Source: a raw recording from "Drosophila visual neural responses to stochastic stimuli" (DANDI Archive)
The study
The authors altered ion channel expression in single cell types of the fly motion-detection circuit, to ask how the timing of excitatory and inhibitory inputs to the direction-selective T4 and T5 cells bears on speed tuning.

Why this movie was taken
It is one of many recordings of neurons in flies with different channel manipulations. Here a living female Drosophila expresses the bacterial sodium channel NaChBac in Mi1, an excitatory medulla input to T4. Mi1 neurons in the optic lobe are imaged by two-photon microscopy (930 nm) with GCaMP6f, which brightens as calcium rises. One grey panel shows fluorescence. Visual stimuli were used in the session, but what was shown during this clip is not stored. The clip is an excerpt (raw frames 7585-8364 of 10105), 0 to 59.69 s, 195 frames about 0.31 s apart, each averaging 4 raw frames, so faster changes are blurred; times assume 13 Hz (a series header says 3 Hz, taken to be an error). Frames appear already motion-corrected, which can leave black margins and jumps; bleaching is not corrected. Horizontal stripes or uniform flicker are probably stray stimulus light. Scale is not recorded; orientation may be rotated or mirrored.

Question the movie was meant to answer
How does calcium in Mi1 neurons expressing NaChBac behave over time during a visual stimulation session, and where in the field does it change, if at all?

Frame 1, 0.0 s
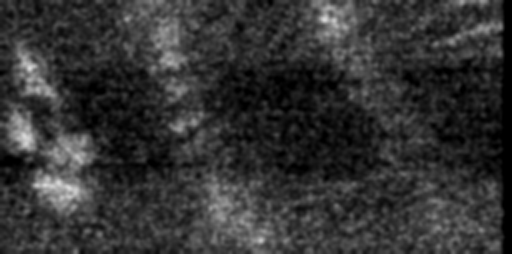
Mi1 neurons repeat once per visual column in the fly medulla. From a cell body in the outer cortex, each sends a neurite inward, with arbors known to lie around layers M1, M5 and M9–M10. They belong to the ON pathway: light hyperpolarizes the photoreceptor target L1, L1's inhibitory glutamate release onto Mi1 falls, and Mi1 depolarizes, exciting T4 dendrites in M10 with acetylcholine. L1 is not the only route, because GABA also shapes Mi1's light response and removing the glutamate-gated chloride channel from single ON cell types does not abolish it (PMC6845231). NaChBac adds a slowly inactivating sodium current that could prolong a depolarization, although in Kenyon cells it instead lowers excitability and calcium entry (PMC12487611). GCaMP6f reports calcium, not voltage or the sodium current itself.

At the start, the Mi1 arbors carry uneven, moderate GCaMP6f signal. Two fainter, broken bands run obliquely across the field, separated by dim neuropil, and are probably arbors of neighbouring columns at different medulla layers, though this frame cannot assign the layers. Four compact, rounded patches at one edge are probably cell bodies. The frame cannot tell elevated calcium from stronger reporter expression or better focus. The diffuse lift along the two long borders is probably stray stimulus light, so only changes confined to labelled structures will count as Mi1 activity.

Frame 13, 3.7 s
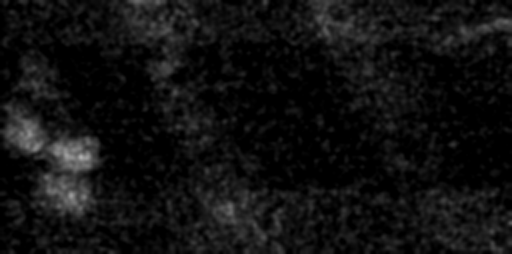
The Mi1 arbors may lose calcium late in this interval, after staying fairly strong until 2.5 s. Both oblique bands are well filled at 2.5 s, weaken by 3.1 s, partly recover at 3.4 s and are faint at 3.7 s, about 70% below their 2.5 s level. The dark neuropil between them also darkens, but the arbor loss exceeds that lost stray light. Both could follow from a dimmer screen: Mi1 is an ON cell, so L1 would resume inhibiting it and its calcium channels would close. The stimulus is unknown, however, and a focus shift could also dim the bands; the far-side process fades in the same frame.

The three lower cell bodies fade less, by just under half. The uppermost does not follow them closely: it drops by 1.5 s, recovers partly by 2.5 s, then becomes faintest. In many neurons somatic calcium changes more slowly than calcium in fine arbors, which could explain the difference, though tissue moving through focus could too. One fall cannot show whether NaChBac prolonged the preceding signal.

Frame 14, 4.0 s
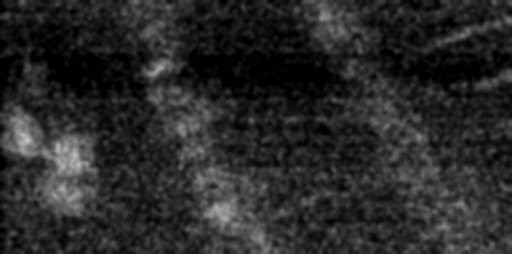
The Mi1 arbors regain about half of their lost signal along both bands within about 0.3 s, but this is weak evidence that calcium has risen. Much of the neuropil between the bands brightens too, as stray light would make it. In the strip that stays dark, a short piece of the first band still sharpens and brightens, so stray light is not the whole explanation.

A small shift of the brain through the focal plane may contribute: the cell bodies brighten only slightly and change outline, with the lower two now almost merging, and a second thin process appears at the far side, away from the cell bodies. That process is probably an Mi1 neurite rather than an air-filled trachea, because in another recording of this fly similar processes join an arbor band and dim and brighten with it.

A real ON depolarization remains possible, since GCaMP6f can rise this fast and relief from inhibition would reach many columns together as the screen lightens. Nothing here isolates an effect of NaChBac.

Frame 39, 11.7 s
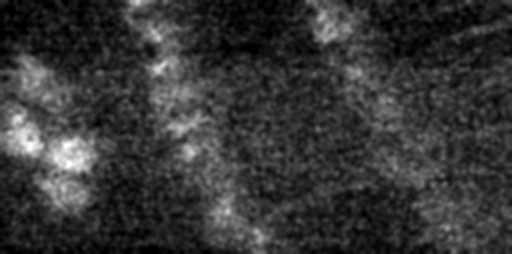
The Mi1 arbors probably lose calcium as one phase of the visual stimulus begins and regain it when that phase ends about 5 s later. Horizontal striping, probably fast-flickering stimulus light, starts at 4.3 s. Both bands are still bright in that first striped frame, then fall by more than half by 4.9–5.2 s and stay mostly low, with a partial rise near 7.5 s. Striping ends at 9.2 s and the arbors brighten in that same frame, ending as a row of separate bright spots in the first band. Such spots fit the column-by-column repeat of Mi1 arbors.

A motion-correction margin from 4.9 to 9.8 s shows that the brain also shifted. It was still near its largest when the arbors recovered at 9.2 s, however, so displacement alone does not explain the recovery. A pattern that gives Mi1 less sustained ON drive could let inhibition close its calcium channels.

The cell bodies do not follow the bands. The lowest is brightest between 6.5 and 8.0 s, while its neighbour is faint at 6.5 s but bright again by 11.7 s. Their outlines change too, so movement through focus probably explains this exchange. No NaChBac effect can be separated.

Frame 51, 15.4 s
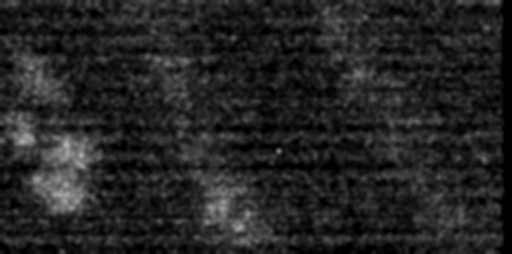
The Mi1 arbors lose most of their signal by 15.4 s, probably as calcium falls in a second striped stimulus phase, with brain movement shaping where it is lost. Striping returns at 14.2–14.5 s, about 10 s after it first began. The arbors are still fairly bright at 14.5 s and dim over the next second, much as they did at 4.3–5.2 s. Persistence of both bands in the first striped frames therefore does not count against a visual cause, since inhibition and calcium clearance take time.

The loss is uneven: the first band keeps its end nearest the lower cell bodies while the rest nearly vanishes. A motion-correction margin grows from 14.8 s, so tissue leaving focus probably contributes to that pattern. A stimulus crossing columns could do so too, but the second band shows no clear matching bright segment.

Stray light does not explain the arbor signal itself: at 12.3 s the neuropil between the bands is very dark, yet both remain visible. The cell bodies remain visible, though the brightest fades between 12.3 and 12.9 s, before the striping. Falling calcium or defocus could explain that, and no NaChBac-prolonged signal can be identified.

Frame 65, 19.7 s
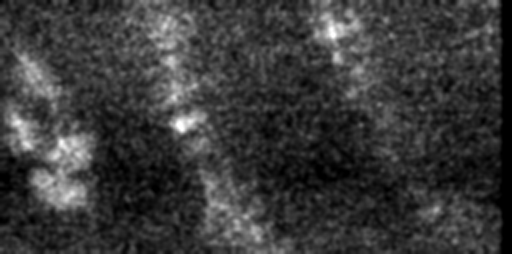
The Mi1 arbors probably regain calcium when the striped stimulus phase ends. Through that phase they stay low on average, with brief partial rises at 16.3–16.6 and 18.5 s. Striping fades between 19.1 and 19.4 s, and over the same 0.6 s most of the first band, the upper end of the second and all four cell bodies brighten. The motion-correction margin barely changes during this rise, so a sideways shift did not cause it. Relief from inhibition would depolarize many columns together and open calcium channels in arbors and somata. NaChBac could add to it, but there is no control here to show that.

Stray light lifts part of the field at 19.7 s, yet tissue around the lower cell bodies stays dark, so it cannot explain their rise. Some refocusing may still contribute: the uppermost cell body sharpens into a narrow profile, while the thin far-side process, clear at 18.2 and 19.1 s, fades.

One spot midway along the first band is faint at 18.2 s, brighter at 18.5 s, weaker at 18.8 s and brightest at 19.7 s. It may be one column's arbor, but so uneven a course also fits tissue drifting into focus.

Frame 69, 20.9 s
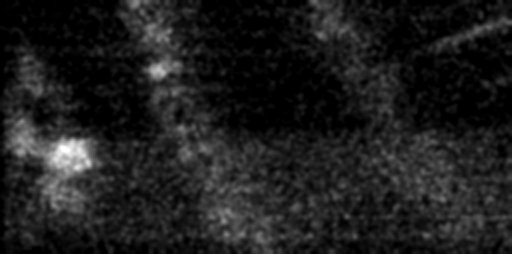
The Mi1 arbors stay strong to 20.6 s but change which parts carry the signal, then dim partly by 20.9 s. The swap is probably mainly focal. The spot midway along the first band is still bright at 20.0 s and weakens at 20.3 s, while another spot, farther toward the band's upper end, becomes strong and stays so. At the same step the motion-correction margin disappears, and one cell body brightens as its lowest and uppermost neighbours fade. Different columns therefore probably come into the focal plane as the brain returns. Total arbor signal hardly changes through this swap, so the rise at 19.7 s is not undone by it.

The last dimming, by up to a third, is not just lost stray light: the first band's lower end fades even as its surroundings lighten. Arbor calcium may have fallen, since GCaMP6f can decay over a few hundred milliseconds, but defocus remains possible. The bright cell body holds its signal, yet sustained somatic signal alone cannot show that NaChBac prolonged a depolarization.

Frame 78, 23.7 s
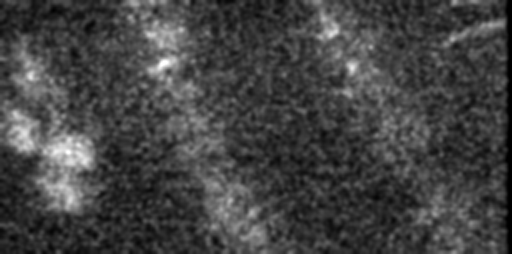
The Mi1 arbors dim and recover, but brain motion through focus still explains much of this. The persistent spot in the first band, possibly one column's arbor, is bright at 21.8 s, faint at 22.2 and 22.8 s, and brightest at 23.4 s. Stray light does not drive that cycle: tissue around the spot lightens between 22.2 and 22.8 s without restoring it. The spot may therefore carry a real calcium rise after 22.8 s, as its calcium channels open.

Against this, the thin far-side process is sharp at 22.8 s and lost at 23.4 s, just as the spot and cell bodies recover. So quick a somatic dip and return also fits refocusing better than slow calcium clearance. By 23.7 s the process and a motion-correction margin are back, while the spot remains bright, so focus alone may not explain everything. Two spots also appear in the second band then, without revealing a NaChBac effect.

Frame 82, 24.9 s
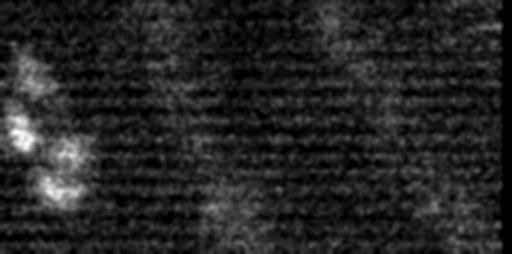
The Mi1 arbors brighten along nearly the whole length of both bands at 24.3 s, then lose about two thirds of that signal by 24.9 s, probably as calcium falls at the start of a third striped stimulus phase. Striping begins in the bright frame itself, again about 10 s after the previous onset, and again the arbors are dim about 0.6 s later. That delay suits returning inhibition and GCaMP6f decay. The brain's displacement changes little across the fall.

The neuropil is darker at the peak than at 23.7 s, so stray light did not cause the rise. Simultaneous brightening in two probable layers fits a depolarization spreading through whole Mi1 cells, perhaps a brief response to the stimulus change. The thin far-side process fades at the peak and returns at 24.6 s as the bands weaken, so some axial movement is likely as well.

The cell bodies keep far more signal, and one even brightens, while the two lower ones shrink. They may clear calcium more slowly or be less driven by the stimulus. The persistent upper spot has already lost prominence by 24.0 s, so it shows no NaChBac-prolonged calcium rise.

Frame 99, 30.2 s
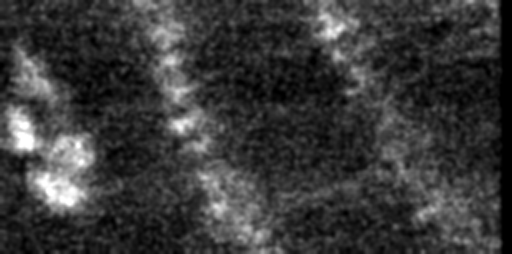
The Mi1 neurons end this interval with strong signal in arbors and cell bodies together, and a shared calcium rise is likely because it follows the end of the striped stimulus phase. While striping lasts, the arbors stay weak on average, with only brief partial rises near 26, 28 and 28.6 s. Striping ends at 29.2 s, and by 29.8–30.2 s the first band has about doubled. The brain's displacement hardly changes over that step, so it is not simply a return to focus. Dark neuropil at 30.2 s also argues against stray light.

The cell bodies keep a different course. They dim as the arbors partly recover, are weakest around 27.4–27.7 s, and then recover unevenly; the uppermost nearly vanishes at 29.2 s. Focal movement could separate them from the arbors, and it probably sharpens the somata at 30.2 s.

At 30.2 s, a faint process crosses between the bands. It is probably an Mi1 neurite linking arbors in different medulla layers, which supports my layer interpretation. NaChBac could amplify a shared depolarization, but this rise cannot isolate its effect.

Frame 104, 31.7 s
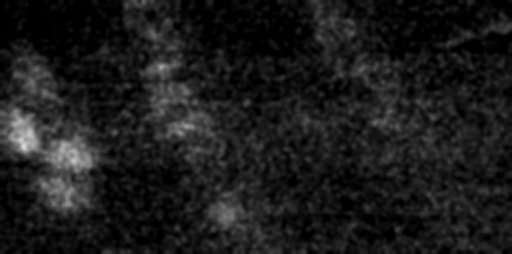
The Mi1 neurons lose signal in arbors and cell bodies, with a brief rebound at 31.1 s. The bands are already faint by 30.8 s, although stray light lifts the lower tissue, so less stray light did not cause that drop. At 31.1 s the lower end of the first band gains a bright spot and the two lower cell bodies merge into one profile. The far-side process becomes sharp at the same step, and the motion-correction margin shrinks. Tissue moving through focus therefore probably drives most of the rebound, and the process no longer simply trades places with the arbors.

Between 31.4 and 31.7 s the cell bodies dim together while largely keeping their outlines, and both bands weaken. A shared calcium fall after depolarization ends is plausible, but reduced light collection or a small axial shift would look similar. Such a fall would argue against a sustained NaChBac effect here, without excluding a shorter one. The process crossing between bands is lost by 30.8 s, so its support for my layer interpretation remains slight.

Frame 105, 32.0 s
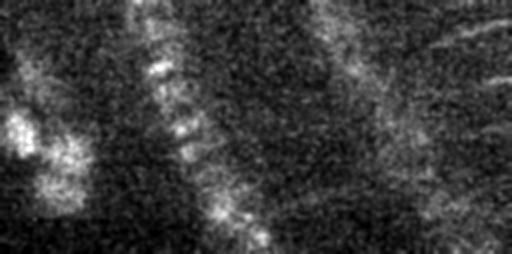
The Mi1 arbors roughly double their signal along both bands within 0.3 s, while their cell bodies gain about 40–50%. In the first band, two faint spots sharpen and brighten in place, a third becomes distinct between them and the lower end, and the lower end refills. The second band also fills farther down. A shared depolarization could open calcium channels in many columns' arbors before somatic calcium rises as much. However, sharper spots and newly distinct far-side processes also fit refocusing. Stray light lifts the neuropil too, but cannot by itself produce such compact spots.

At least two roughly parallel processes now lie beyond the second band, and a faint strand reappears between the bands. Repeated strands crossing layers fit Mi1 neurites. The bands could be M1 and M5, with axons continuing toward M9–M10, or M5 and M9–M10, with neurites arriving from M1; which side of the field is outer is not settled, so neither is the type of the rounded cell bodies. The rebound interrupts the decline I described at 31.7 s, leaving no clean decay for judging NaChBac.

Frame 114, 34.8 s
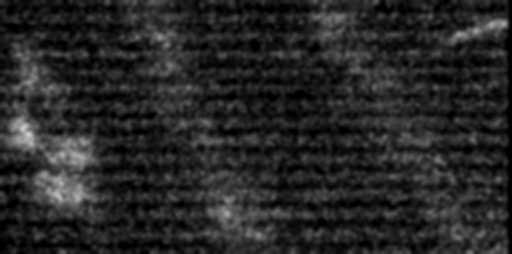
The Mi1 arbors hold strong signal for about 2 s, apart from brief dips, and then lose most of it between 34.2 and 34.8 s, probably because their calcium falls at the start of a fourth striped stimulus phase. Striping returns at 34.2 s, while both bands are still bright. By 34.5 s the first band has lost nearly half its signal, before any motion-correction margin appears, so sideways displacement did not start the fall. Returning inhibition that closes Mi1's calcium channels fits this order.

During the plateau, the upper bright spot of the first band, possibly one column's arbor, stays in place through 33.8 s while the far-side processes fade and return. Its signal is thus steadier than most earlier spots, but steadiness alone cannot show that NaChBac is prolonging calcium entry. One lower cell body brightens at 32.6 s, after the arbors refilled, and stays bright through 33.2 s. Delayed somatic calcium could explain this, though its neighbour below changes less.

The cell bodies dim with the arbors, but less. The far-side process is weak at 34.5 s and sharp at 34.8 s, so some axial movement probably joins the later part of the fall.

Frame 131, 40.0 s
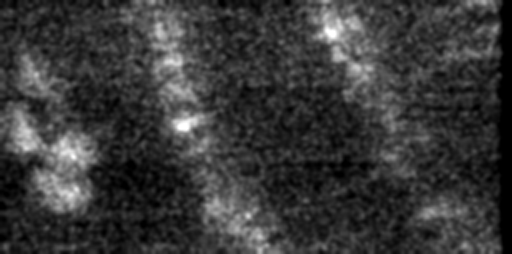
The Mi1 arbors stay weak on average for about 4.5 s, broken by brief rises at 36.0, 37.2 and 38.2 s, then strengthen together between 39.4 and 40.0 s. The final rise probably reflects calcium entry after the striped stimulus phase ends: striping fades at 39.1–39.4 s, the first band more than doubles within 0.6 s, and the second band and cell bodies rise with it. The brain's displacement is almost unchanged during this step, and dark tissue around the lower somata argues against stray light as the cause.

During the weak phase, one spot in the first band, possibly one column's arbor, is bright at 37.2 s, weaker at 37.5 s, bright again at 38.2 s, lost at 39.1 s while two patches nearer the upper end strengthen, and back in the same place at 39.7–40.0 s. Local relief from inhibition could depolarize these columns at different moments. However, the second band and somata also dim at 39.1 s, so axial motion probably contributes. The spot's repeated loss gives no sign of a sustained NaChBac plateau, though defocus could hide one.

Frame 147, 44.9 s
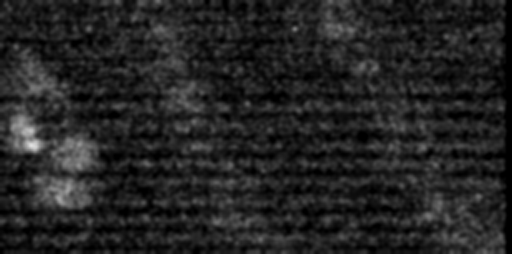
The Mi1 arbors lose nearly all their signal between 44.3 and 44.9 s, and this is probably a real calcium fall driven by the visual stimulus. The first band dims by about 70%, while the cell bodies dim by roughly 30–50% and keep similar outlines and positions, and the brain's displacement hardly changes. Striping starts at 44.3 s, as it did near 4, 14, 24 and 34 s, and each time the arbors were weak within about a second. This 10 s recurrence suggests a repeating stimulus phase in which inhibition of Mi1 returns and its calcium channels close. Slower somatic clearance could leave the cell bodies brighter.

Before that, the arbors are strong for about 4 s with short dips. The upper spot of the first band, possibly one column's arbor, is bright at 40.9 s, weak at 41.5 s and brighter again in the same place at 42.5 s. A far-side process sharpens at the dip, so refocusing probably contributes there. NaChBac did not hold arbor calcium high for long after the stimulus changed, though no control is available.

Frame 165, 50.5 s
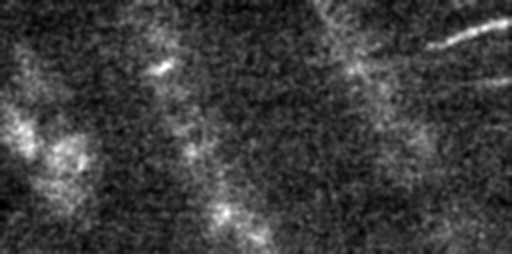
The Mi1 arbors recover in bursts over about 4 s, and this time much of their signal returns before the striped stimulus phase is over. Both bands are faint at 45.8 s, brighten briefly at 46.2–46.5 s, fall again by 47.7 s and are strong at 48.9 s, with striping ending only at about 49.2–49.5 s. Calcium may therefore rise within the striped phase, perhaps as local contrast in the pattern changes. Brain motion also contributes, because the motion-correction margin briefly disappears at 48.0 s. Dark tissue around the first band's lower end at 49.5 s argues against stray light as the source of that segment's signal.

One lower cell body brightens together with the brief arbor rise at 46.2–46.5 s, peaks at 46.8 s and fades by 47.7 s. Its slightly later peak would fit slower somatic calcium, but refocusing could look the same.

By 50.5 s, different spots are bright in the first band, the lower somata nearly merge and the far-side process is sharp, just as the motion-correction margin disappears. Refocusing probably explains that swap. The recovery shows no distinct NaChBac effect.

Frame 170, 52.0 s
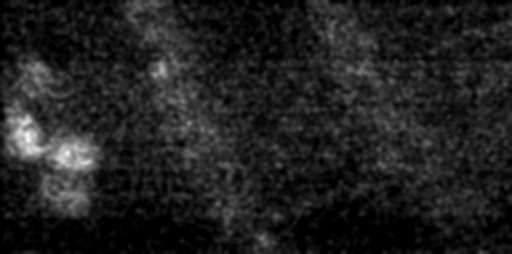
The Mi1 arbors rise and fall twice within about 1.5 s, ending at 52.0 s with roughly half their peak signal, while their cell bodies keep more. No striping or sideways displacement accompanies these changes, so they are faster events within one stimulus phase. In the first band, spaced spots become distinct at 50.8 s, weaken at 51.1 s and return in much the same places at 51.4 s, as expected of repeating columnar arbors. Arbor calcium could follow renewed inhibition this quickly, with somatic calcium clearing more slowly: the somata are still bright at 51.7 s as the bands fade.

However, the far-side process also fades at 51.1 s, sharpens at 51.4 s and is lost at 52.0 s, so axial motion probably contributes unless it is itself an active neurite. The uppermost soma also changes outline at 52.0 s.

A strand between the bands at 50.8 s modestly supports my layer interpretation. The upper spot's quick weakening shows no NaChBac-sustained plateau.

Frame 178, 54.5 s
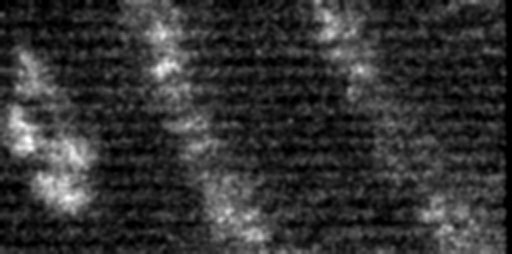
The Mi1 arbors rise three times in 2.5 s, each within about 0.3 s, and fall twice between. Signal is strong at 52.3 s, weak at 52.9 s, back at 53.2–53.5 s, low at 54.2 s and strong again at 54.5 s. Both bands rise together, and the upper spot of the first band returns to the same place, as expected if relief from inhibition repeatedly depolarized many columns.

The far-side process is sharp in both strong and weak phases and lost in both, so it cannot by itself show when focus dims the arbors. Motion still matters: the motion-correction margin switches sides between 53.2 and 54.2 s, and the somata change outline at 54.5 s. They also dim with the arbors at 52.9 s, quickly for somatic calcium clearance.

Striping recurs at 54.5 s, on its 10 s schedule. The bright arbors in this first striped frame do not break the pattern, because they were also bright in the first striped frame near 4, 24, 34 and 44 s and fell only afterwards. A change of stimulus may briefly excite Mi1 before inhibition returns. These brief rises show no NaChBac-sustained plateau.

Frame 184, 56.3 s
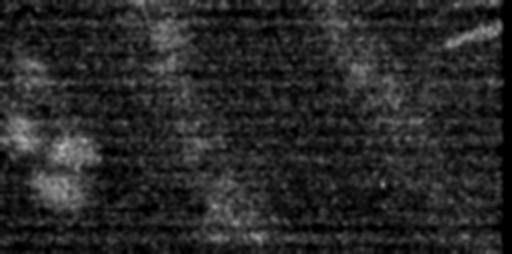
The Mi1 arbors lose their strong signal within about 0.6 s of the start of striping, the sixth such fall on the 10 s schedule, and regain only part of it. Calcium probably falls as inhibition returns, with focal movement shaping the details. At 54.8 s the first band fades while the second holds its signal and fills farther down, one cell body becomes brightest and the far-side process turns sharp. Arbors of the same columns would not be expected to diverge like this through calcium alone, so axial motion probably acts at that step. By 55.1 s both bands, most cell bodies and the process are dim, while the sideways displacement has changed little.

At 55.7 s a short, intense streak appears midway along the first band, as the second band's upper end also brightens. It could be local calcium entry in one column, but it is largely gone by 56.0 s, fast even for GCaMP6f, so a neurite segment crossing the focal plane is likelier. The cell bodies end dimmer, the lower two rounded and separate. No NaChBac-prolonged signal is evident.

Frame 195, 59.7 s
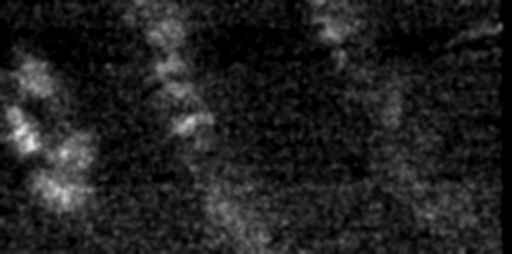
The Mi1 arbors stay low through most of this striped stimulus phase, with patchy local rises, and strengthen along the first band as it ends. Striping fades from 59.1 s and the first band's upper part nearly doubles by 59.7 s with little change in displacement, as after earlier phases, so a calcium rise is likely. Arbors and somata then stand out against dark neuropil, so stray light is not their source.

One spot midway along the first band, probably one column's arbor, is bright at 57.2, 57.8, 59.1 and 59.7 s in the same place, and faint at 57.5 and 58.5 s, when the far-side process is sharp. The tissue therefore probably alternates between focal positions, which also supports refocusing for the 55.7 s streak.

Several cell bodies are bright at 56.9 s while the upper arbors remain faint. Somatic signal therefore does not simply lag the arbors, although the same focal movement could brighten these cells.

Across the clip, Mi1 arbor signal alternated with the stimulus phase, higher without striping and lower with it. Fast fluctuations rode on both. There was no clear NaChBac-sustained plateau outlasting a phase, but motion, the unknown stimulus and the missing control prevent a firm conclusion about the channel.

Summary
Mi1 neurons relay ON signals to T4: light reduces inhibitory glutamate release from L1, Mi1 depolarizes, and its own calcium channels open; GABA contributes to this ON response too (PMC6845231). NaChBac could amplify or prolong that depolarization, and GCaMP6f reports the resulting calcium.

Two bands, probably Mi1 arbors in two medulla layers, rose and fell on a 10 s cycle, beside a group of probable cell bodies. Striping, probably flickering stimulus light, lasted about 5 s in each cycle, starting near 4, 14, 24, 34, 44 and 54 s. The arbors were usually still bright as it began, fell within about 0.3–1 s, and recovered around its end. In all six striped phases both bands were dimmer than in the plain phase before, by 28% (first band) and 21% (second) on average. Mean stray light hardly differed, so a dimmer screen is not the likely cause; a different pattern in time or space is.

Fast changes of 0.3–1 s rode on this cycle. Brain motion through focus probably caused many of them, because cell bodies changed outline and a thin far-side process came and went.

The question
The movie answers this largely for where and when signal changes. Arbor calcium probably follows the stimulus phase: high for about 5 s, low for about 5 s, with no steady trend over the minute. The change is strongest in the two arbor bands and weaker in most cell bodies.

The brain also shifted sideways on the same cycle, but this does not explain it all. In frames with the same displacement, the arbors were still about 30% dimmer during striping. At 34.2–34.5 s they fell before any margin appeared. Other recordings agree: the arbors dimmed with striping in another clip of this fly and, without such a shift, in a fly overexpressing slowpoke, but only slightly in a second NaChBac fly. The alternation is therefore not special to NaChBac.

I saw no NaChBac-sustained plateau outlasting a stimulus phase. Without control Mi1 cells under the same stimulus record, the movie cannot show whether NaChBac changed the size or timing of the responses; in Kenyon cells it even reduced excitability (PMC12487611).

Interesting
1. The arbors are often brightest just as striping begins (4.3, 24.3, 34.2, 44.3 and 54.5 s), then collapse. Mi1 may respond briefly to the stimulus change before inhibition returns. Moderate confidence in the pattern here, low in the cause: no such peak stood out in two other recordings. Test: synchronized stimulus records at full frame rate.

2. Arbors lose more signal than somata (about 70% against 30–50% at 44.9 s). Calcium may be compartmentalized or clear more slowly in somata; but one lower soma follows displacement strongly, and the bodies' cell type is not proven. Test: volumetric imaging with a calcium-insensitive red marker.

3. Fixed spots along the first band probably mark single columns. An upper spot is strong when the brain is little displaced, while a middle one stands out at 19.7, 40.0 and 59.7 s, when it is displaced. Focus probably selects which columns are seen. Fairly sure. Test: single-cell labelling and receptive-field mapping.

